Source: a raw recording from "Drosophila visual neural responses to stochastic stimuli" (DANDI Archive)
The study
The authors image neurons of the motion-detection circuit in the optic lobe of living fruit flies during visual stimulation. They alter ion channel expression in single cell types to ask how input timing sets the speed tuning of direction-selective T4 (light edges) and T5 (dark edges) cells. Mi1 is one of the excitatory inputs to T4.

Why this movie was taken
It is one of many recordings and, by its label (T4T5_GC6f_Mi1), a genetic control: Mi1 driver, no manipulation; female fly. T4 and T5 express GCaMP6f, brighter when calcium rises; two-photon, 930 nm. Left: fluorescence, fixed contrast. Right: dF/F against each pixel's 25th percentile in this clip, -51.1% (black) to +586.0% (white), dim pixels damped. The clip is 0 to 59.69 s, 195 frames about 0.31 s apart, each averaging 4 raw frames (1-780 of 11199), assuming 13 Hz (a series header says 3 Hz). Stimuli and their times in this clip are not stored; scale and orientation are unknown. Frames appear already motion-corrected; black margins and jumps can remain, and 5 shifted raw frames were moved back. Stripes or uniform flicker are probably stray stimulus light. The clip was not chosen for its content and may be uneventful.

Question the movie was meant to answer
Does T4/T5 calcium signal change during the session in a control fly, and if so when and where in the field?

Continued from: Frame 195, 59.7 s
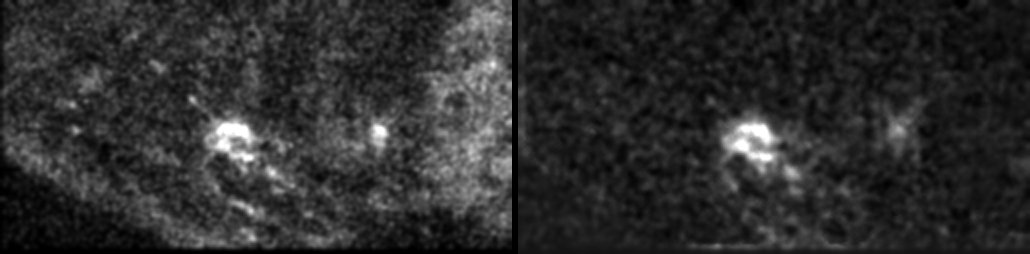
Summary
T4 and T5 cells detect moving light and dark edges. From other work, their dendrites combine differently timed inputs from neighbouring columns, including Mi1 onto T4, and depolarisation admits calcium, which GCaMP6f reports. Here the population rested most of the time between brief, intense sweeps of calcium. Activity ran from the tissue margin inward at 10.5 to 13.5 s and 22.8 to 25.2 s, the opposite way at 33.2 to 36 s and, more weakly, at 45.5 to 47.7 s, and inward again from 58.5 s, unfinished at the end. Each complete sweep crossed most of the field in about 2 to 3 s, usually with a second, parallel front beside the dense region. Scattered groups lit before the sweeps at 10.5, 33.2 and 58.5 s. Groups dimmed in place as neighbours lit, which fits columns driven in turn by a moving edge. Slight tissue shifts accompanied several events without explaining them.

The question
Yes, the T4/T5 calcium signal changes. The clearest rises, several hundred percent dF/F, are at 8.9, 11.1 to 13.5, 22.8 to 24.9, 33.2 to 35.7, 45.8 to 46.5 and 58.5 to 59.7 s. They lie mainly in the dim area between margin and dense region, and also in a patch at the margin (12.3 to 13.5 and 33.2 to 34.5 s). The dense region changes little: one local rise at 1 to 4 s and weak, diffuse ones later. Stimulus times are not stored, but stray light outside the tissue rose around the first, third and last sweeps and fell around the second and fourth. The alternation suggests light edges (mainly T4) and dark edges (mainly T5) in turn, each shown in two opposite directions. Three other control flies have bouts at nearly the same times, as a shared stimulus programme would produce. One minute of one control fly shows no effect of Mi1 and no speed tuning.

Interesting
First, opposite sweeps used neighbouring strips. Both inward sweeps shared most of their area, while the outward ones ran nearer the dense region with less overlap. In the lobula plate, T4 and T5 of one preferred direction share a layer and opposite directions lie in adjacent layers (PMC5582866), so the dim area is probably lobula plate and the active processes axon terminals. The separation is fairly sure, the anatomy less so. Edges in four directions with a layer marker would test it.

Second, the cells stayed almost silent for some 7 s while the screen was apparently bright and steady (14.5 to 21 and 38 to 45 s), then answered when light fell. Motion, not sustained light, seems to drive them. The silence is sure; its cause needs the stimulus log.

Third, a curved neurite and the margin patch lit together near 12 to 13 s and 32 to 35 s, in sweeps of opposite direction but both with rising light, and not in the two falling-light sweeps. T4/T5 cell bodies lie in the lobula plate cortex (PMC6338461), so these may be T4 cell-body fibres and somata. The recurrence is fairly sure, the identity a guess. A calcium-insensitive red marker would decide.

